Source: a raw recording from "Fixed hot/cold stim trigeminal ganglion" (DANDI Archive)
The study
The authors image larval zebrafish neurons by two-photon microscopy while flowing water is warmed and cooled in a fixed sequence. They target the trigeminal ganglion, which holds the head's somatosensory neurons; the archive also names the lateral hypothalamus.

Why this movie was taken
One of several planes per fish, each with its own run; not chosen for its content and may be uneventful. Fish 79, 5 dpf, nac -/-; Elavl3-H2B:GCaMP6s (neuronal nuclei, brighter when calcium rises). 'vglut' in the file name may mean an unlisted second label. Single plane (index 0), one panel; neighbouring brain and ganglia may be in the field. 0-1073 s, 198 frames, each averaging 13 raw frames (5.4 s), so brief events are blurred. 0.434 µm/pixel; smoothed, fixed contrast, gamma 0.75. No motion or bleaching correction: sideways or depth shifts can mimic activity. Possibly rotated or mirrored. Water (°C): 24.8 at 0 s, 18.8 at 77, 25.8 at 114, 24.3 at 135, 31.3 at 171, 29.0 at 194, 34.4 at 222, 32.0 at 320, 18.9 at 411, 18.1 at 497, 25.1 at 542, 25.7 at 626, 32.5 at 659, 32.4 at 731, 25.7 at 807, 24.6 at 866, 18.7 at 920, 18.2 at 970, 29.2 at 1022, 25.9 at 1052, 32.3 at 1073.

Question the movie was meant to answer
Does fluorescence of neurons in this plane change with water temperature, and if so where, when and for warming or cooling?

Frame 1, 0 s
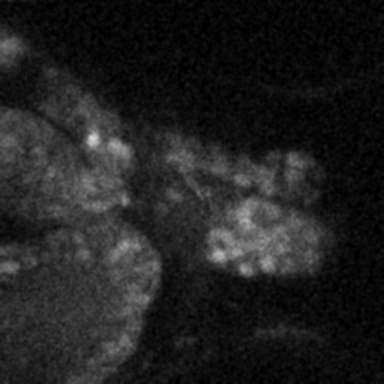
The field holds the edge of the larval brain and, separated from it by a dim gap, a compact cluster of neurons that is probably the trigeminal ganglion, though a neighbouring cranial ganglion such as the lateral-line or statoacoustic cannot be excluded from one plane. In larvae the trigeminal ganglion lies between eye and otic capsule, close against the anterior lateral-line ganglion [PMC10423815]. A looser chain of cells beside the cluster may therefore be a second ganglion or part of the same one. Trigeminal neurons send one axon branch into head skin as free endings and another into the hindbrain. Other work shows that a subset fires to noxious heat above 37 °C, hotter than this water gets, and still does so without TRPA1b, so a partner such as TRPV1 probably senses it [PMC12633415]; cold-responsive cells are less well understood. Temperature-gated channels depolarise the endings, spikes reach the soma, and calcium entering through voltage-gated channels spreads into the nucleus, where H2B-GCaMP6s reports it with a lag of seconds. The warming and cooling water will test which cells follow absolute temperature and which follow its rate of change.

At 24.8 °C the tissue is at baseline. Several somata along the compact cluster's brain-facing and lower margins, and a few at the brain's edge, outshine their neighbours, but one frame cannot separate ongoing activity from higher expression or better focus. The brain's dim, finely textured interior is probably neuropil, which lacks labelled nuclei.

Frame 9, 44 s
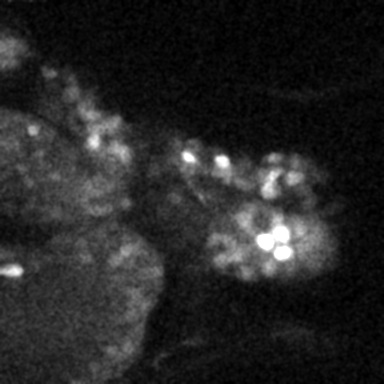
Sensory neurons begin firing in the first cooling ramp, with the water near 22 °C. Through 27 s the ganglion stays near baseline. By 38 s a central group in the compact cluster begins to brighten, and by 44 s three adjacent nuclei there far outshine the rest, along with two in the neighbouring chain and, more weakly, several at its outer end. Nuclei in the group along the brain's outer edge, separated from the brain by a dark line, brighten roughly two- to threefold in the same frames. Most other cluster cells do not join, so this is selective recruitment. Probably cold-gated or cold-inhibited channels depolarise some of these cells' skin endings and spiking loads their nuclei with calcium. Touch or a struggle could also drive them, especially the sudden central group, because the tissue jumps by about 1 µm just as it starts to brighten.

The lower-margin cells that were bright at baseline dim with that jump, so focus probably contributes to the weaker changes. A cell deep in the brain brightens from about 27 s, before the ganglion, so it is not simply driven by these neurons.

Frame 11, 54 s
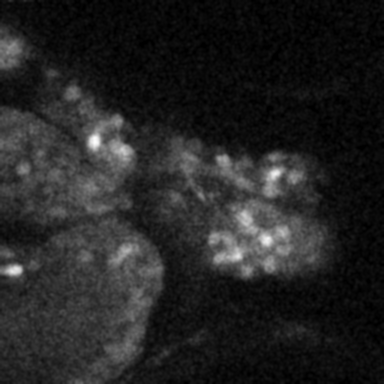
The cluster's central neurons stop firing, or slow sharply, while the outer chain and the outer-edge group keep their drive. Two of the three central nuclei have lost most of their signal by 49 s; the third stays bright a frame longer and is only modestly above its neighbours by 54 s. Two chain cells fade with them: the one nearest the brain almost to background, the other only by about half. This staggered fall suggests calcium pumping and buffering in each cell after spiking ends, rather than loss of focus alone. By contrast, a pair of outer chain nuclei and several outer-edge nuclei remain clearly raised at 54 s, and the brightest outer cell is still climbing.

The water is still cooling, so this splits the population. The central group may adapt, respond to a narrow temperature band, or have fired during a brief touch or struggle, whereas the cells that hold their signal are better candidates for cooling or cold drive. Repeat cooling can separate these.

The brain-facing cells of the cluster regain brightness by 54 s, probably partly because the tissue resettles. The deep brain cell stays bright, so its signal outlasts the central group's.

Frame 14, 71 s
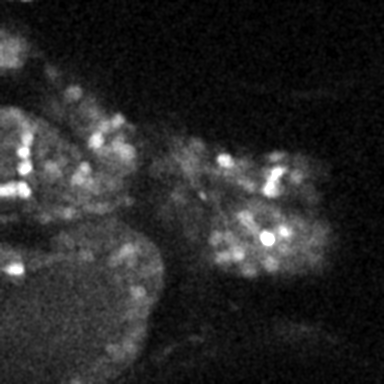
Neurons in the brain are recruited group by group late in the first cooling, while drive in the outer chain and outer-edge group keeps building. One brain cell loads its nucleus with calcium from 60 s, a neighbouring row joins by 65 s, and by 71 s an adjoining column and a weaker group nearer the brain's edge are active. This spread over about 10 s looks like building network drive, perhaps a thermal or arousal response.

The outer chain's brightest nucleus climbs without a break from 49 s, its neighbour joins from 65 s, and outer-edge nuclei reach roughly three to four times their starting signal. A rise that grows as the water nears 19 °C fits cooling-driven firing better than touch. The compact cluster behaves differently: its central nucleus sinks towards its neighbours by 65 s, then that nucleus and, more weakly, one beside it shine abruptly at 71 s. A second burst without rewarming argues against simple adaptation or a single narrow temperature band there; intermittent firing or a struggle fits better. The deep brain cell also peaks at 71 s.

The cluster's brain-facing cells stay recognisable through this interval, so a focus shift hardly explains the brain's stepwise recruitment.

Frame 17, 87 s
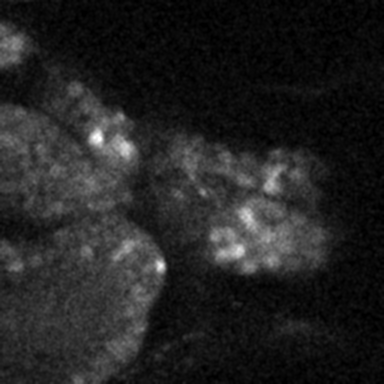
The brain network, the outer chain and the outer-edge group fall quiet as the water turns from its coldest logged point, 18.8 °C at 77 s, and begins to rewarm. The outer chain pair is still near its peak at 76 s, clearly weaker by 87 s and close to its starting level by 98 s; outer-edge nuclei follow the same course. Their fall from the turning point onward fits loss of cooling drive, with residual calcium then pumped out. The brain's row and column stay bright through 76 s, are clearly weaker by 82 s and are indistinct by 87 s. In the cluster, the central nucleus is already dimming at 76 s and blends into its neighbours by 87 s, so its burst need not have ended with rewarming.

One neuron at the brain margin facing the ganglion switches on abruptly by 82 s and is weaker by 87 s. It is a candidate for warming onset, though one brief event could be spontaneous.

The cluster's bright brain-facing nuclei change little here, so a moving focal plane does not explain a fall of this size in the chain and brain.

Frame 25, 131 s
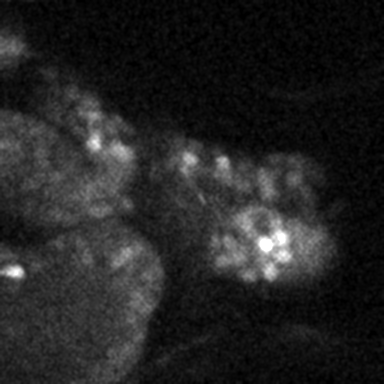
Rewarming from 18.8 to 25.8 °C leaves the ganglia quiet, then a subset of sensory neurons fires abruptly as the water eases back toward 24.3 °C. No strong recruitment is visible from 93 to 125 s. By 131 s three adjacent central nuclei shine, with a cell at the lower margin and the two chain cells that fired at 44 s. The outer chain cells and nearly all of the outer-edge group, which rose through the first cooling, do not join. So this is not the same population as the cooling-driven one. The central group has now fired both near 20 °C and near 24 to 25 °C, which argues against simple cold-level coding. Slight cooling could explain it, but the tissue jumps by more than 1 µm in this very frame, as it did at the first burst, so touch or a struggle is the stronger rival.

A deep brain cell begins brightening by 125 s, before the ganglion, then intensifies; this order resembles the first burst and could reflect arousal or motor drive.

The brain-margin neuron fades by 93 to 98 s while warming continues, so it does not signal sustained warming. The cluster's brain-facing cells dim gradually through rewarming, from focus drift or falling activity.

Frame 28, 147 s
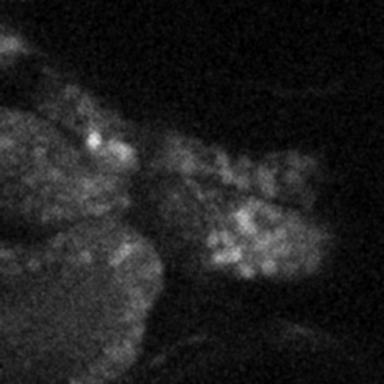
The recruited sensory neurons fall silent as the water probably turns from slight cooling to warming. At 136 s the burst is still near its peak: the three central nuclei remain bright, the weakest of them has strengthened, and a second nucleus beside one chain cell has joined. By 142 s only one central nucleus stands modestly above its neighbours, and by 147 s it has merged with them, while the chain cells fade too. Ending just after the logged 24.3 °C at 135 s fits cells excited by cooling and released by warming, but the first burst ended with no logged rewarming, so a brief touch or struggle still fits.

Calcium clearance probably explains much of the fall, although the brain-facing cells brighten again as the tissue shifts, so a focus change may steepen it. These cells could instead be warming-activated, but their earlier swings make that weak evidence.

The deep brain cell is already much weaker at 136 s and is lost by 142 s, so it leads the ganglion in both onset and decline.

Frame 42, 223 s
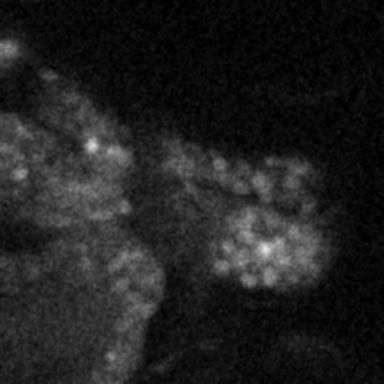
A central group of sensory neurons keeps firing intermittently as the water warms toward 34.4 °C, so neither cooling nor cold alone drives it. By 158 s, late in the rise to 31 °C, one central nucleus shines with two neighbours and a lower-margin cell, in the same frame as one of the largest tissue jumps of the recording so far, about 1.5 µm. All are near baseline at 174 and 185 s, around and just after the logged 31.3 °C. The central nucleus peaks again at 196 s, near the 29.0 °C dip, flickers at 212 s, and remains raised at 223 s. Firing in both thermal directions weakens my earlier cooling-on, warming-off reading; touch, flow or struggling, or mixed thermal and mechanical sensitivity, fits better.

The chain shows no matching burst at 158 s, but its brain-facing cell brightens from 185 to 212 s and fades by 223 s, so the two groups are not locked together. Tissue shifts blur weaker changes, yet the central nucleus differs between similarly placed frames, supporting real calcium entry.

Near the hottest water a small volley runs through the brain group that fired late in the first cooling: one of its nuclei is bright from 207 to 223 s, and a neighbour flashes for about one frame at 218 s. So that group is not reserved for cold. A neuron low on the brain margin also begins to load calcium by 223 s, a separate candidate for heat drive.

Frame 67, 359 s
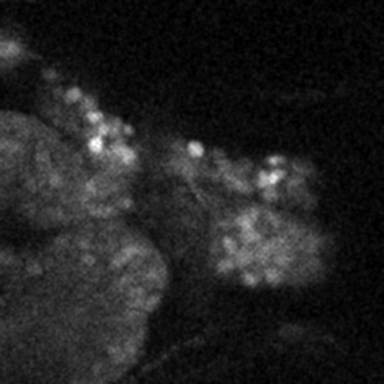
Cooling from the hot plateau now recruits neurons progressively, mostly outside the compact cluster. One nucleus in the group along the brain's outer edge begins loading calcium by 310 to 316 s, with the water still near 32 °C and only about to cool, and others follow as the ramp begins. A brain-facing chain cell emerges at 321 s and is bright by 338 s; outer chain cells follow from about 340 s, strongly by 359 s, mid-ramp toward 18.9 °C. A rise building over about 40 s suggests sustained firing driven by cooling or relief from heat, unlike the cluster's brief bursts. Focus may shift too, but neighbouring chain cells stay dim.

The compact cluster's central nucleus shows only weak flicker from 245 s and does not join. My assignment of that cluster as trigeminal is therefore less secure: the chain behaves more like a thermosensory population, and the cluster could be lateral-line or statoacoustic.

The neuron low on the brain margin holds a plateau from 256 to 283 s, dips, fires again near 310 s and is lost by 338 s. It builds during and after the hottest water and stops as cooling begins, so it is a candidate for heat drive. The deep brain neuron bright at 223 s is gone by 245 s, so it does not signal sustained heat.

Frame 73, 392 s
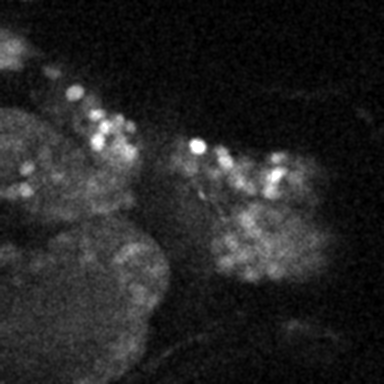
Continued cooling, through the mid-20s to about 21 °C, drives further recruitment in both the chain and the group along the brain's outer edge. The brain-facing chain cell, already active at 359 s, climbs to its brightest by about 376 s and stays there. Cells in the middle of the chain begin loading calcium at about 370 to 376 s and are distinct by 392 s, and outer cells brighten further. In the outer-edge group several clustered nuclei and an isolated one strengthen over the same half minute, by roughly half to twofold. This staggered entry suggests that cells have different cold thresholds, though slow indicator build-up could also delay the dimmer ones.

The compact cluster does not join, and its lower-margin cells dim slightly, so a global temperature effect on the indicator is unlikely. This further favours the chain as a thermosensory population, and the outer-edge group now behaves the same way.

Two deep brain nuclei, with a fainter neighbour, appear only at 392 s, where the group that fired late in the first cooling lies. They follow the sensory rise by over 30 s, so they may be downstream or arousal-related, but they have been seen in one frame only and persistence is untested.

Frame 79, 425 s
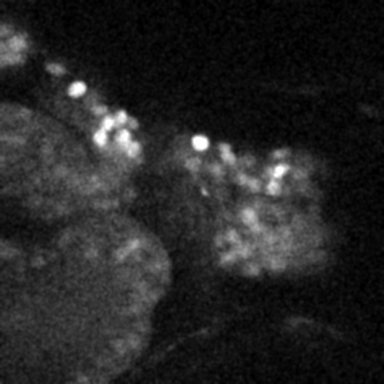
The chain's sensory neurons keep firing as cooling ends, while brain neurons answer with only a brief volley. The brain-facing chain cell stays bright past the logged 18.9 °C at 411 s and through 425 s, suggesting tonic cold drive. Mid-chain cells weaken by 425 s, and outer ones slightly, so some may be adapting or following cooling rate, though the tissue also shifts. In the group along the brain's outer edge, an isolated nucleus and several clustered ones strengthen, so recruitment there continues.

The deep brain pair strengthens at 398 to 403 s, confirming that it was not a single-frame focus artefact, then fades and is lost by 419 s. Scattered nuclei in the neighbouring brain lobe, including two near its ganglion-facing margin, switch on by 403 s, remain bright at 409 s and have mostly cleared by 414 s. This sequential, transient recruitment late in cooling resembles the first ramp; it could reflect phasic cold processing, arousal or a motor bout. The compact cluster still does not join.

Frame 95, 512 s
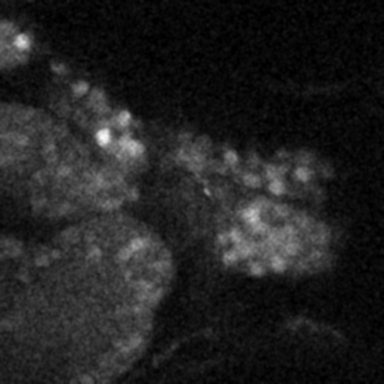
The cold-recruited neurons divide by how long they hold their drive while the water stays between 18.9 °C at 411 s and 18.1 °C at 497 s. The brain-facing chain cell drops sharply by 441 s and merges with its neighbours by 468 s, and by 497 s it and the first mid-chain cell keep less than a fifth of their rise. My suggestion of tonic cold drive in the brain-facing cell was wrong; it probably follows cooling rate or adapts. Outer chain cells decline over tens of seconds, most to about a third, one to about two-thirds.

The group along the brain's outer edge is mixed. One nucleus, the first to rise, is back at baseline by about 450 s, and others lose half or more of their gain. Two still hold most of it at 497 s, and begin to fade as rewarming starts. A nucleus in the small cell group beyond climbs gradually from about 420 s, peaking near 496 s and still bright at 512 s. These are the better candidates for sustained cold coding. The compact cluster keeps the same bright nuclei throughout, so focus drift plays little part, and cells that fade beside cells that persist must be losing calcium. The group's brightest nucleus has outshone the rest since the start, so its persistence says little about cold.

A mid-chain cell has a second peak near 479 to 490 s, then fades by 512 s, perhaps firing spontaneously or responding to touch.

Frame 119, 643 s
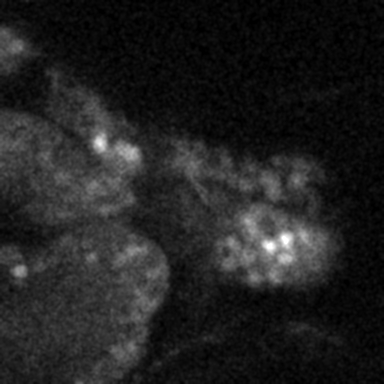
Rewarming releases the remaining cold-recruited neurons, and the next warming ramp then reactivates the compact cluster. The outer-edge nuclei and the one in the small group beyond fade during the rise from 18.1 to 25.1 °C and are at baseline by about 545 s, which fits loss of sustained cold drive. The group's brightest nucleus stays visible through the 25 °C plateau to 643 s, so it looks tonically active or strongly labelled. At 534 to 545 s, late in the rise, two chain cells, one in the brain-facing half and one mid-chain, are bright, and both fade by 550 to 556 s. The compact cluster's familiar ring of nuclei dissolves at that same moment, so the plane has moved in depth and may have exposed other cells. A brief warming response is possible but unsafe.

The cluster is quiet until 637 s. By 643 s, about midway from 25.7 to 32.5 °C, three central nuclei, probably the earlier trio, load calcium while the chain stays dim. This repeats the firing late in warming at 158 s and makes a warming contribution more plausible. The deep brain cell that led the earlier bursts climbs slightly just before and fires with them, and the tissue shifts, so a struggle still fits.

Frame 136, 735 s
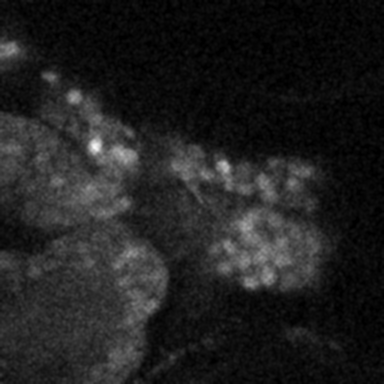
The central sensory neurons of the compact cluster end their burst by the time the water reaches 32.5 °C at 659 s, and the deep brain cell falls silent with them. No burst of that size follows on the hot plateau, which argues against tonic heat coding. The central nucleus only flickers, most clearly at 686 s and again at 730 s, with no temperature step to explain it. Spontaneous, touch-related or struggle-linked firing remains likely, and some of this flicker matches small field-wide wobble.

Activity moves elsewhere. A neuron in the brain-facing half of the chain loads calcium by 692 to 703 s, weakens at 719 s and brightens again by 735 s, suggesting intermittent firing. Toward the far end of the outer-edge group, one nucleus emerges by 686 s and keeps rising. Sustained warmth may drive it, though the plane is also returning after the warming shift. It is not the nucleus that led the 316 s rise, so it does not undercut a cooling reading there.

At 708 s several nuclei in the brain group that fired late in both deep coolings flash together for a single frame, in steady 32 °C water. As at 218 s, that volley cannot be a cold response, which favours arousal or a motor bout. The brain-margin neuron active through the first hot plateau hardly rises now, so its heat drive does not repeat.

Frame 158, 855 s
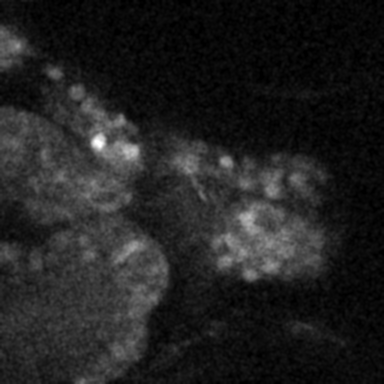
Cooling from the hot plateau again recruits the chain's sensory neurons, and they quieten once the ramp slows, the clearest repeat so far of a cooling-rate response. As water falls from 32.4 °C at 731 s to 25.7 °C at 807 s, a brain-facing chain cell, probably the one active in the earlier ramp, emerges by 773 s, peaks near 801 s, and is lost by 855 s. Mid-chain and outer cells follow a similar course. They fade while the water still creeps down to 25 °C, and the chain was mostly quiet near 25 °C after rewarming, so rate and direction of change matter more than absolute temperature. Probably cooling opens cold-sensitive channels or closes background potassium channels in the endings, then firing adapts.

The outer-edge nucleus that led the earlier ramp rises again by 746 to 752 s, neighbours strengthen by 795 s, and they mostly fade by 855 s, which supports cooling drive in that group too. Its brightest nucleus stays on throughout, so it looks tonic or strongly labelled.

The neuron firing at 735 s pauses, peaks at 817 s and remains modestly bright, so it is not tuned simply to warmth. Beyond a faint flicker near 763 s the compact cluster shows no burst; its small changes fit focus drift.

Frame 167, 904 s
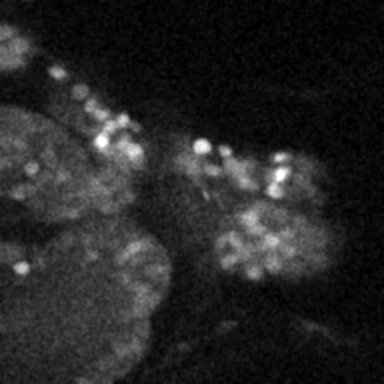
Two stimuli seem to drive the chain here: an abrupt event just before cooling, then the cooling ramp itself from 24.6 °C at 866 s toward 18.7 °C. At 861 s the compact cluster's central trio fires abruptly as the tissue jumps by nearly 1 µm, and two outer chain cells step up in that frame and the next, before the water has begun to fall fast. The trio is largely cleared by 871 to 877 s and shows no second burst during the ramp. Touch, struggling or spontaneous drive is therefore likelier than cooling for the trio and for this first step in the chain.

The outer cells hold their signal and climb again from about 888 s. Mid-chain cells strengthen from the same time, and a brain-facing cell climbs from 893 s to its brightest by 904 to 910 s. Nuclei in the outer-edge group strengthen gradually, most clearly by 904 s. This later, staggered rise is the chain's clear response to cooling from a mild start. Cells probably differ in cold threshold or in sensitivity to cooling rate.

The deep brain neuron switches on between 882 and 888 s and stays bright; two weaker cells in the neighbouring lobe appear by 904 s. Following the outer chain cells, they could be downstream, though arousal would look similar.

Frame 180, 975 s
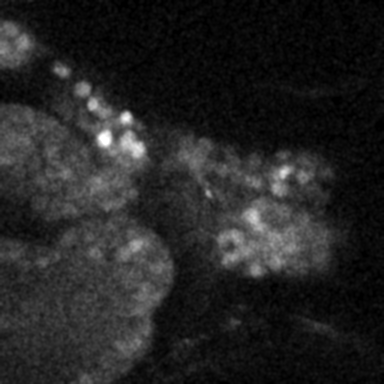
The chain's sensory neurons lose their drive once cooling stops, although the water stays near 18 °C, again favouring a phasic, adapting response. The brain-facing cell is bright through 926 s, shortly after the logged 18.7 °C at 920 s. By 942 s it is a dim nucleus still in view, so calcium has really fallen. Its neighbour holds until 937 s, then it and the mid-chain cells fade by 953 s. Outer cells decline more slowly, with one still raised at 975 s, so adaptation probably varies between cells.

The outer-edge group stays active through 975 s, suggesting slower adaptation or sustained cold drive.

Several nuclei in the neighbouring brain lobe flash at 915 s and have mostly cleared by 926 s. Similar volleys came near the end of both earlier ramps to about 19 °C. Some of the same nuclei flash again, more weakly, at 964 s on the cold plateau, and they also fired in hot water at 218 and 708 s. Cold may make the volleys likelier, but arousal or a motor bout explains the whole series better than temperature coding.

The compact cluster's trio fires at 926 s and clears by 953 s, with no consistent place in the thermal cycle. The deep brain neuron peaks with it and fades by 937 s.

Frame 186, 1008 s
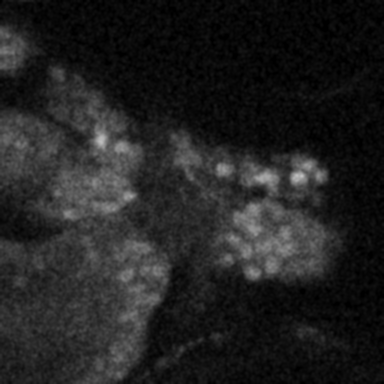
Rewarming from 18.2 °C toward 29.2 °C releases the outer-edge neurons from cold drive, while different chain neurons seem to switch on. The outermost nuclei of the outer-edge group and the last raised outer chain cell fade by 986 to 991 s, while the compact cluster still shows the same ring of nuclei, so this early fall probably reflects real calcium clearance. It supports sustained cold drive in that group, as in the 534 s rewarming.

A mid-chain nucleus and an outer chain cell emerge at 991 s, strengthen by 1002 s and are joined by neighbours at 1008 s. They could be warming-activated, and a mid-chain cell also brightened late in the earlier rewarming. However, from 997 s the ring dissolves into a different set of nuclei and the thin process between ganglion and brain dims, so the plane is moving in depth and may be exposing other cells.

The same drift makes the late fading of the brightest outer-edge nucleus, and the new nuclei along the brain lobe's margin, unreliable as activity.

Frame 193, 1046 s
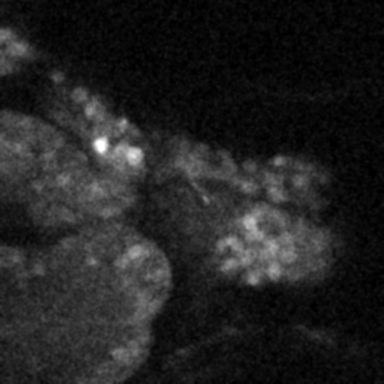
The tissue settles back toward its earlier depth as the water peaks at 29.2 °C and then cools toward 25.9 °C, so this interval mixes returning cells with real activity. The compact cluster regains its ring of nuclei between 1035 and 1046 s, while the chain cells and brain-lobe margin nuclei that emerged around 1000 s fade. That pattern makes their apparent warming activation look largely like exposure of other cells. One mid-chain nucleus dims by 1013 to 1019 s, before the ring returns, so a brief warming response there remains possible.

In the outer-edge group, one nucleus loads calcium from about 1019 to 1024 s, before the ring has returned, peaks near 1035 s and is much weaker by 1046 s. This is probably a real burst. The same nucleus fired similar bursts near 871, 920 and 964 s, during cooling and on the cold plateau, so it looks like an intermittently firing neuron rather than one tuned to the turn from warming to cooling. The group's brightest nucleus recovers, suggesting that its fading near 1008 s was mainly a depth effect. A chain-facing neighbour strengthens through 1046 s; renewed cooling drive is plausible, but refocusing would look similar.

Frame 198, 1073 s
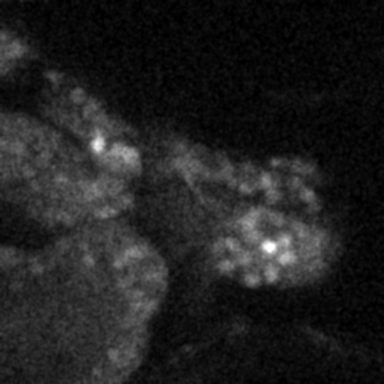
The compact cluster's central sensory neurons fire again as the water rewarms from 25.9 °C at 1052 s to 32.3 °C at 1073 s. They are quiet through 1057 s. One nucleus begins loading calcium by 1062 s, and by 1068 s it shines with two neighbours; at 1073 s it remains bright while the neighbours fade. The surrounding ring stays recognisable, so this is not mainly refocusing, though the tissue does shift. I earlier said these bursts had no consistent place in the cycle, but firing also occurred during the warming around 158 and 643 s, each time near 29 to 31 °C, so warming through that range may raise their firing probability. Against this, the equally fast rewarming just before 1006 s raised them only slightly, in a moving plane, and bursts during cooling still leave touch, struggling or spontaneous activity possible.

The chain-facing outer-edge neuron stays bright to 1051 s, then fades as its brighter neighbour weakens less. Calcium clearance after cooling drive ends fits, supporting a real response before 1046 s, though slight drift contributes. An outer chain cell brightens modestly by 1068 to 1073 s, too late to test.

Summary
Temperature-sensitive endings in the skin drive sensory somata, where spiking loads calcium into nuclei carrying H2B-GCaMP6s. Two populations behaved differently here. In the compact cluster, a central group fired brief, abrupt bursts (44, 71, 131, 158, 196, 643, 861, 926, 1068 s) during both cooling and warming; at the onset of the bursts at 44, 131, 158, 643 and 861 s the tissue moved about 1 µm per frame, over three times its average. The neighbouring chain, and a group along the brain's outer edge, instead built up over tens of seconds in all four cooling ramps (about 38-77, 316-425, 746-817 and 866-926 s). The brain-facing chain cell adapted within about a minute of the water settling; some outer chain and outer-edge cells kept most of their drive on the cold plateau until rewarming. One brain group gave short volleys late in the three ramps to about 19 °C (60-76, 392-409, 915 s), but also at 964 s in steady cold and at 218 and 708 s in hot water, so these are not purely cold responses. The thermal channels involved are not shown.

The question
Yes for cooling, unresolved for warming. The chain and outer-edge group brighten with cooling and dim when it stops or reverses: both are bright at 425 s, when the compact cluster is not, and mostly dimmer at 855 s near 25 °C. They did so in each of the four ramps, and chain cells in two other planes of this fish also rose in the first and later coolings. Warming is unresolved: the central group fired during warming at 158, 643 and 1068 s, but also during cooling (44 s) and slight cooling (131 s), and it usually fired with tissue movement. The main confound is that the tissue slides with water temperature, over about 5 µm, and apparently shifts in depth with it, most abruptly after fast warming (around 534 and 997-1035 s). That can create false warming responses. It cannot explain chain cells fading at steady cold while their neighbours and the cluster stay unchanged. No tail movement was recorded, and ganglion identity is uncertain.

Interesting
1. One deep brain neuron rose before the cluster's bursts at 44 and 131 s, and peaked with those at 71, 131, 158, 643 and 926 s. It may carry motor or arousal drive, with the central group sensing the resulting movement. Some larval trigeminal neurons answer touch and anterior lateral-line neurons answer moving stimuli [PMC10423815]; swimming suppresses many, but not all, lateral-line hair cells [PMC6947483]. Moderate confidence in the movement link, low for the cell type. Record tail movements, paralyse the fish, and label ganglia with type-specific markers.

2. By the end of the long cold plateau, cells kept anywhere from almost none to about nine-tenths of their rise. Rate-sensitive and sustained cold cells may exist side by side, or one type may adapt at different speeds. Moderate confidence for the spread, low for the cause. Apply steps and ramps of several speeds with volumetric imaging, then block or mutate candidate channels.

3. The brain-facing chain cell and a mid-chain neighbour rose about twofold or less in the first cooling but several-fold in the ramp from 866 s, which covered nearly the same temperatures at the same rate. Earlier heat or repeated ramps may sensitise them, although drift could have brought them into focus. Low confidence. Repeat identical mild cooling with and without prior heating, in drift-corrected volumes.

